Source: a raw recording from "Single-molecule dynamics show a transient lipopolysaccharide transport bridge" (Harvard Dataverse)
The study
The authors film single dye-labelled Lpt subunits (LptA, B, C, D or E) in bacteria, inferred to be live Escherichia coli. By general knowledge, these proteins carry LPS from the inner to the outer membrane. The collection covers different labelled subunits, induced LptC variants or an LptC-LptA fusion, and LpxC inhibition, with controls; fast recordings serve tracking and slower ones spot lifetimes.

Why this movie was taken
It is one of several uninduced controls for the fusion experiment. Cells carry an arabinose-inducible LptC-LptA fusion; no arabinose was given. Grey spots are labelled LptB, the cytoplasmic ATPase of the inner-membrane complex (subunit inferred from strain numbers; tag and dye unknown). TIRF lights only the cell side next to the coverslip; cell outlines are not shown. One panel, 150 frames 0.50 s apart, 0 to 74.8 s, the start of a 200 s recording. The spot-rich 30.7 µm crop is enlarged to 0.080 µm per pixel, smoothed and background-subtracted, with fixed contrast and no bleach or drift correction. Spots may also vanish by bleaching, blinking or leaving the lit zone; some may be dye on the glass. No stimulus is recorded.

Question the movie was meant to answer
How long do LptB spots stay visible, and do they move, without induction of the fusion?

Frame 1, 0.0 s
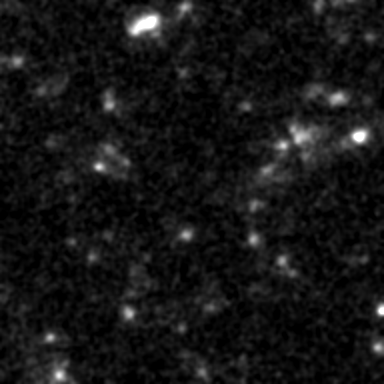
LptB is the cytoplasmic motor of the LPS transporter. From other work, two copies of it sit beneath LptF and LptG in the inner membrane, where ATP binding and hydrolysis drive LPS out of the bilayer. LPS then passes via LptC onto a periplasmic bridge of LptA, which docks on LptD/E in the outer membrane. An LptB molecule held in this assembly should therefore move slowly, and probably even less when a bridge tethers it to the outer membrane, whereas LptB free in the cytoplasm would diffuse too fast to form a sharp spot at this frame rate. Spot lifetime and movement thus probe how stably LptB is held when the LptC-LptA fusion is not induced.

At the start, labelled LptB is sparse and uneven. Compact spots stand apart, while others sit within faint, roughly cell-sized patches, probably the lit undersides of bacteria carrying several labelled molecules or some mobile LptB. The elongated, saturated patch near the top, about 2–3 µm long, is too bright for one molecule and may be a heavily labelled cell or an aggregate. Isolated spots could be single complexes or dye on the glass; one frame cannot distinguish them, nor show movement or residence time.

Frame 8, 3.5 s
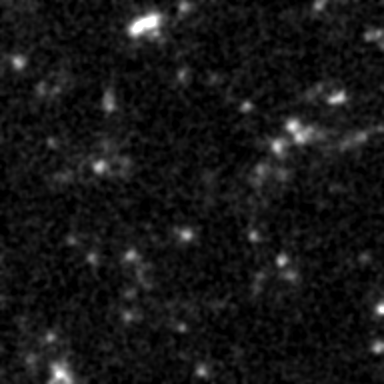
Over these 3.5 s LptB shows two behaviours: much of it is held in place while some spots are lost. Many spots, including isolated ones and one in the patch at left centre, stay within about a spot width. That is far too little movement for free cytoplasmic LptB, and it fits a motor held in a slow membrane complex, perhaps one bridged to the outer membrane, although dye stuck to glass would look the same.

In the curved row at right, two neighbouring spots last to 1.0 s but are gone by 2.0 s, leaving haze around the upper one. The bright spot at the row's far end dims between 0.5 and 1.0 s, then loses its compact core between 3.0 and 3.5 s. Such drops suggest several dyes bleaching in turn, but LptB release is possible. The faint streak left there, about 3 µm long, is cell-sized and probably reports mobile LptB. A new spot sharpens in the nearby cluster at 3.5 s, from capture, unblinking or a chance pause.

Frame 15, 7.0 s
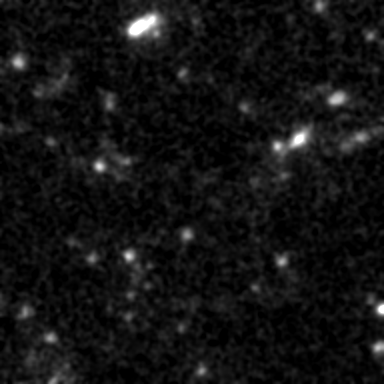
LptB now separates more clearly into a held fraction and one that rearranges within a cell-sized area. In the right-hand cluster, the lower-left spot stays fixed. Beside it, the spot that had sharpened at 3.5 s blurs by 4.5 s. Three distinct spots are resolved there at 6.0 s, one of them at the same point as the 3.5 s spot, and by 7.0 s there is one bright, elongated spot. A return to one point within 3 s, followed by loss within half a second, fits brief repeated captures or a blinking dye on a held LptB; the changing neighbours fit a few mobile LptBs, probably in membrane complexes, slowing or overlapping.

A clearer capture occurs left of the lower centre: a spot that formed by 3.5 s brightens at 4.0 s and holds its place to 7.0 s. Near the centre, a second spot appears about 1 µm from a persistent one by 4.5 s and is gone by 6.5 s, suggesting a brief pause, binding or a dye switching on and off. The lower-left bright spot loses its core by 4.5 s, leaving haze, so release or bleaching remains possible. Several isolated spots have stayed in place for 7 s, consistent with long-held LptB or dye on glass.

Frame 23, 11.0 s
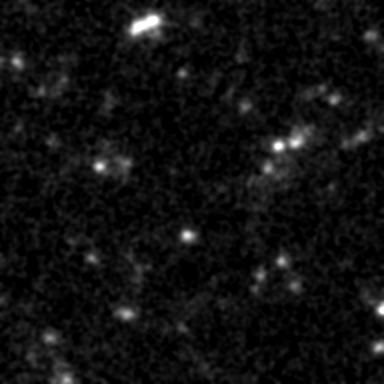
LptB keeps its two modes, held and mobile, and individual spots are now lost at clearer moments. The spot left of the lower centre drops to a faint trace within one frame, between 7.0 and 7.5 s, ending a stay of about 4 s. That abruptness fits one dye bleaching or one complex leaving; the frames cannot separate these. The elongated spot in the upper right proves to be two neighbours roughly 0.6 µm apart: the outer one goes dark within one frame, between 10.0 and 10.5 s, while the inner one stays in place with little change. Two LptBs held side by side, one of which bleached or left, explain this better than several labels at one point.

In the right-hand cluster, the lower-left LptB spot remains fixed past 11 s, while its neighbour stretches, resolves into two at 9.5 s and dims. Below them, a cell-sized haze sharpens into a spot at 8.5 s, smears by 9.5 s and holds a spot again at 11.0 s, probably mobile membrane-bound LptB pausing.

Around a persistent spot at lower right, fainter neighbours appear from 10.0 s; whether these are captures or brief pauses needs later frames.

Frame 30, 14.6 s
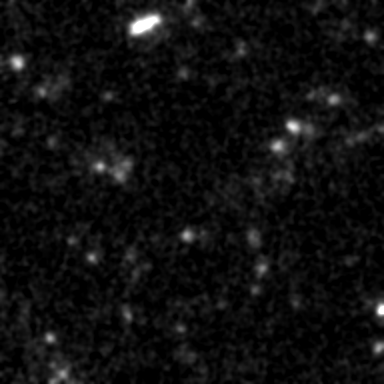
LptB's mobile fraction keeps rearranging around held molecules, and one long-lived spot is now lost. In the right-hand cluster, the lower-left LptB spot stays in place throughout. Its neighbour is compact until 12.0 s, is only haze by 13.1 s, and a bright spot stands about 1.4 µm away at 14.6 s, at the same point where spots stood at 3.5 and 6.0 s. That return favours repeated capture at one site, or one held LptB whose dye blinks, over a chance stop by the lost neighbour, although diffusion from there is possible. The spot below them dissolves into haze by 11.5 s, supporting a brief pause rather than stable capture.

At lower right, the persistent LptB spot survives to 14.1 s and is gone at 14.6 s, by release or bleaching. Of its new neighbours, the one below it fades within about a second. The one beside it keeps its place to 13.1 s, then a spot lies about 0.6 µm further along from 13.6 to 14.6 s, so it was either held for about 3 s and then moved, or a second LptB took over. The centre spot weakens and blurs at 13.1 s but recovers in place, so that dip was not dissociation.

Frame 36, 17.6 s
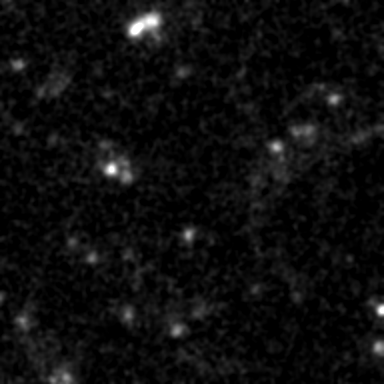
LptB is newly captured at one site while several other held spots are lost. Near the lower centre, beside a faint fixed spot, a second one appears about 0.7–0.8 µm away at about 16.6 s and holds to 17.6 s. In the left-centre patch, the spot that had looked held for over 14 s loses its core between 14.6 and 15.1 s. Another forms across the patch by 15.6 s and lasts to 17.6 s, when a much brighter spot appears about 1 µm from the lost one. Rearrangement within one cell-sized patch fits LptB moving and slowing, probably in membrane complexes, but unblinking or overlap of two molecules could account for the sudden brightness. A long-held spot at the lower left dims at 15.1 s and is gone by 15.6 s.

In the right-hand cluster, the spot seen at 14.6 s holds until 15.6 s and is gone at 16.1 s; fainter spots return there, suggesting a short stay, while its lower-left neighbour and the centre spot remain fixed. The upper-left spot drops at 15.6 s and stays dimmer in place, probably one of several dyes bleaching or one LptB leaving. The large bright patch now resolves into two lobes as it dims, consistent with many labels bleaching.

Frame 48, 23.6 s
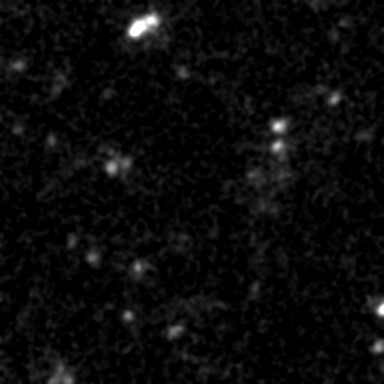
LptB still shows held and mobile behaviour, but the centre site is now lost. Its spot is gone by 18.1 s and reappears, dimmer and in nearly the same place, only at 20.6 s; from 21.1 s it is absent. That single return fits a dye blinking on a held LptB, but a mobile LptB crossing the site is possible. Counting such gaps as release would shorten the apparent lifetime.

In the right-hand cluster, one LptB spot remains fixed while its neighbour holds position from 18.6 to 21.6 s and is lost by 22.6 s. A bright spot then appears about 1.4 µm away at 23.6 s, within reach of a diffusing membrane complex but perhaps a second molecule. In the left-centre patch, the bright spot disappears for one frame at 19.1 s, returns about 0.4 µm away and then stays within a few tenths of a micron while its brightness varies, so LptB there begins to look held, with others passing beside it. A spot at the far lower left, new at 17.6 s, is gone by 19.1 s, a brief stay, while the lower-centre spot captured at about 16.6 s remains.

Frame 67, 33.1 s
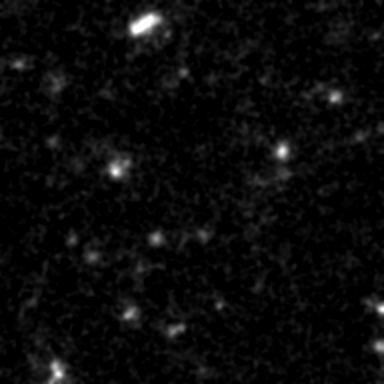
LptB in the right-hand cluster ends a stay of about 25 s, and another spot takes its place nearby. The long-fixed spot is last seen at 26.1 s; almost nothing remains at 26.6 s, then a brighter spot lies about 0.6 µm away at 27.1 s and stays put to 33.1 s. The near-coincidence suggests one complex that moved a little and was held again, but the higher brightness fits a second LptB captured or unblinking next to it.

Below the centre, a faint streak about 4 µm long, with a spot at one end, is visible at 28.1 s. Only haze remains at 30.1–31.6 s, before spots appear at both ends at 33.1 s. This fits mobile LptB pausing within one cell, though two neighbouring cells or unblinking remain possible.

The left-centre core dims at 27.6–28.1 s, shifting by roughly 0.4–0.5 µm, and is compact again by 28.6 s. At the lower left, a spot is back at the site lost at 4.5 s and holds from 25.1 s on, from recapture or a dye recovering. Upper-right and right-edge spots persist throughout, from long-held LptB or dye on glass.

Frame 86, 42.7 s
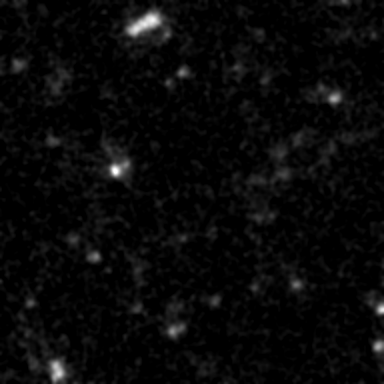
LptB in the right-hand cluster stays held for a measurable spell before its spot is lost. The spot that appeared there at 27.1 s remains bright to 36.6 s, drops to about half at 37.1 s, partly recovers by 38.7 s, then fades in place and is lost by 41.7 s, giving a visible stay of about 14 s. The partial recovery points to blinking or a change in depth as well as possible bleaching of more than one label, perhaps on the two LptB copies expected per complex.

Other stays are short. Both spots on the streak below the centre are gone by 34.6 s, supporting brief pauses there. At lower right, a new spot holds one position from 35.1 to 39.2 s, about 4 s, and is lost within one frame; another is seen about 3 µm away by 41.2 s and shifts roughly 0.7 µm by 42.7 s. They could be one mobile complex or two molecules.

The left-centre core keeps its place throughout, so LptB there now looks held for over 10 s. The upper-right and right-edge spots also persist, still compatible with dye on glass.

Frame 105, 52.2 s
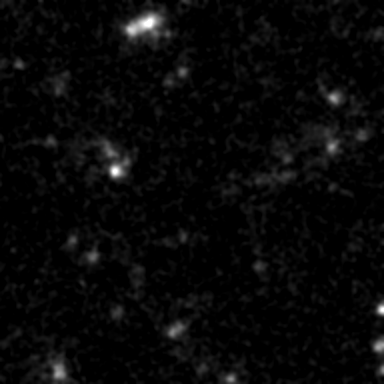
LptB becomes visible again at a point in the right-hand cluster where a spot had been held until about 41 s. A faint spot returns there at 43.2 s, within about 0.1 µm of the former one, is very bright by 43.7 s, falls to roughly half to two-thirds by 46.7 s and is gone by 50.7 s, a stay of about 7 s. Reuse of one point favours a blinking cluster of labels on held LptB, or a site that captures LptB repeatedly; the initial brightness suggests several labels, some of which then bleach or leave. Another spot, about 4 µm away, appears at 46.7 s and remains at 52.2 s, so it must be a different LptB.

At lower right, a faint LptB keeps one place until about 47.7 s while a brighter one, nearly 3 µm away, shows intermittently until 49.7 s. They are seen together in several frames between 42.7 and 46.2 s, so they are two intermittently visible molecules and not the single mobile complex considered earlier.

The left-centre core remains fixed, extending its apparent hold to over 20 s, while signal beside it flickers, probably from mobile LptB.

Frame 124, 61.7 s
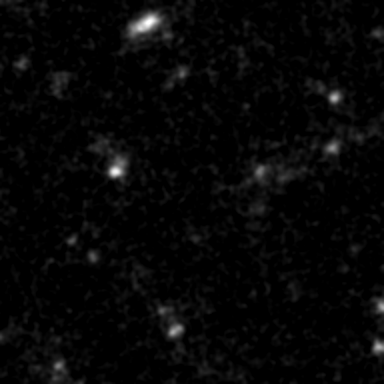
LptB is still split between held and intermittently visible molecules, and several stays can now be followed for longer. The left-centre core remains in place, extending its apparent hold to about 30 s. In the right-hand cluster, the spot present since 46.7 s is still fixed at 61.7 s, an apparent stay of at least 15 s. Its outer neighbour weakens after 58.2 s, by release, bleaching or movement. At the lower left, one of two adjacent spots, held since 25.1 s, is lost between 60.7 and 61.2 s, an apparent stay of about 36 s, while its dimmer neighbour remains.

At lower right, a faint LptB keeps its position to about 59 s while a brighter spot about 2.7 µm away peaks at 54.7 s and is gone by 55.7 s. Their coexistence strengthens the two-molecule reading. In the cluster's haze, several spots sharpen at 59.7–60.2 s; by 61.7 s the brightest is lost and another brightens where a faint one already lay, so this need not be one LptB moving.

The upper right-edge spot fades from about 55 s and is nearly gone by 60.2 s; the light there at 60.7–61.7 s comes partly from a neighbour less than 1 µm away. Blinking or replacement is possible, and the site lies on the edge of the field, so its signal is only partly seen.

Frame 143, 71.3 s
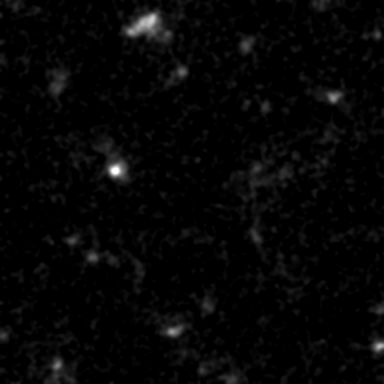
Most long-lived LptB sites outlast this interval, but in the right-hand cluster a well-timed stay ends. The spot held since 46.7 s is last seen at 62.2 s and gone by 62.8 s, giving an apparent stay of about 15.5 s, close to the earlier 14 s one. Loss to haze fits release or bleaching; two such events cannot separate them. The dim upper-left spot, in view since the start, is also gone by 63.3 s.

Visible LptB in the cluster's region is then mostly brief. Below the cluster, a spot is seen at 64.8 s and about 0.5 µm away at 66.3 s, then is lost by 68.3 s. Another, some 6 µm away, holds one place from 67.8 s, is brightest at 67.8 and 69.8 s and blurs by 71.3 s. These are probably short captures or pauses, though blinking would look similar.

The left-centre core is still in place after about 40 s and has not visibly dimmed. Its core often reaches the display limit, and dimmer fixed spots elsewhere hold their brightness just as steadily, so it may be several LptBs, exchange, or simply a stable dye. The upper right-edge site is weak or dark after 64 s; most of the light near it comes from a spot roughly 0.5–1 µm away that shifts from frame to frame, so mobile LptB beside it can be mistaken for the same held molecule.

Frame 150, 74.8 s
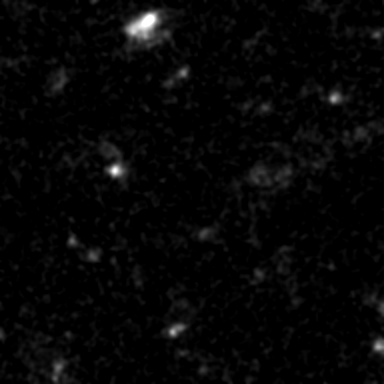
LptB ends the recording as it ran: mobile or briefly paused beside a few long-held sites. In the right-hand cluster it is now only shifting haze, with no held spot. In a streak below, a spot is back at 71.8–72.8 s at the same point as the one that blurred at 71.3 s and is lost by 73.3 s; such a return fits a blinking or recaptured LptB. Another, seen at 71.8 and 72.3 s, shifts about 0.4 µm within the area visited at 64.8–66.3 s before it too is gone. Left of these, a faint LptB signal shifts back and forth over about 1.3 µm from 72.3 s to the end, probably mobile within one cell. A spot above the cluster dissolves by 73.3 s.

The left-centre core has now kept one place for about 46 s, and the lower-centre spot captured at about 16.6 s is still there after about 58 s, undimmed. The large top patch brightens at 72–73 s while isolated spots do not, so bleaching alone cannot explain its changes; unblinking or LptB entering the lit zone is likely.

Without induction, then, visible stays range from about a second to the whole recording. Because bleaching, blinking and glass-bound dye remain unresolved, these are apparent lifetimes, not true dissociation times, and the fusion's effect needs the induced comparison.

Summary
From other work, LptB is the ATPase motor that, with LptF and LptG, drives LPS out of the inner membrane, through LptC and an LptA bridge to LptD/E (PMC6744409, PMC9972910). Without fusion induction, visible LptB showed two behaviours throughout. Some was held: spots stayed within about a spot width for seconds to over a minute, probably in membrane complexes, possibly bridged. Other signal formed cell-sized haze in which spots sharpened and faded within about 1–3 s, fitting mobile LptB that pauses, or blinking. In the right-hand cluster one spot held from 1.5 to 26.1 s; a point about 0.6 µm away was occupied from 27.1 to 41.2 s and again from 43.2 to 50.2 s; a further spot held from 46.7 to 62.2 s, and only haze remained at 74.8 s. The left-centre patch lost its first held spot at 15.1 s and gained a second about 1 µm away at 17.6 s, which settled in one place by about 29 s. The centre spot was lost by 18.1 s and seen again only at 20.6 s. Spots became sparser and haze weaker overall, as bleaching or release would produce. No global change in behaviour was evident.

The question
The movie answers partly. Apparent stays range from about 1 s to the whole recording: the upper-right, upper-middle, lower-left pair and lower right-edge sites keep a spot in place for all 75 s, and are the likeliest to include dye on glass. Stays with a visible beginning and end last about 4, 7, 14, 15.5, 25 and 36 s. Most held spots do not visibly move; shifts of 0.4–1.4 µm (23.6, 66.3, 72.3 s) may be diffusion or different molecules. True binding times remain unknown because bleaching, blinking and glass-bound dye are unresolved. Of stays of at least 1 s, about a tenth last 10 s or more here, as in two other uninduced movies (8–12%); two induced movies gave 13% and 26%, too few to judge the fusion's effect.

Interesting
First, some cell-sized patches remain haze while others hold spots: the upper-left patch is diffuse in most frames, and the right-hand cluster becomes so. Cells may differ in how much LptB is bridged. The pattern is moderately clear, the meaning a guess; outline cells and compare held fractions, with and without LptA depletion.

Second, LptB becomes visible repeatedly at the same points: one in the right-hand cluster was reoccupied within about 0.1 µm after about 2 s of near-darkness, and others were revisited at 3.5, 6.0 and 14.6 s and at 67.8–72.8 s. Meanwhile the lower-centre spot, which appeared at about 16.6 s, stayed to the end without dimming. A stable transport site may recapture LptB, or a held LptB may carry a blinking dye. The returns are clear, their cause uncertain; two-colour LptB and LptD imaging, with local bleaching and recovery, would test this.

Third, the large top patch splits into two lobes by 17.6 s; one is stronger at 23.6 s and the other at 52.2 and 74.8 s, with late rebrightening. LptB may redistribute within a heavily labelled cell, or an aggregate may blink or shift relative to the lit zone. The changes are clear, their cause uncertain; membrane staining, viability dye and focus control would help.

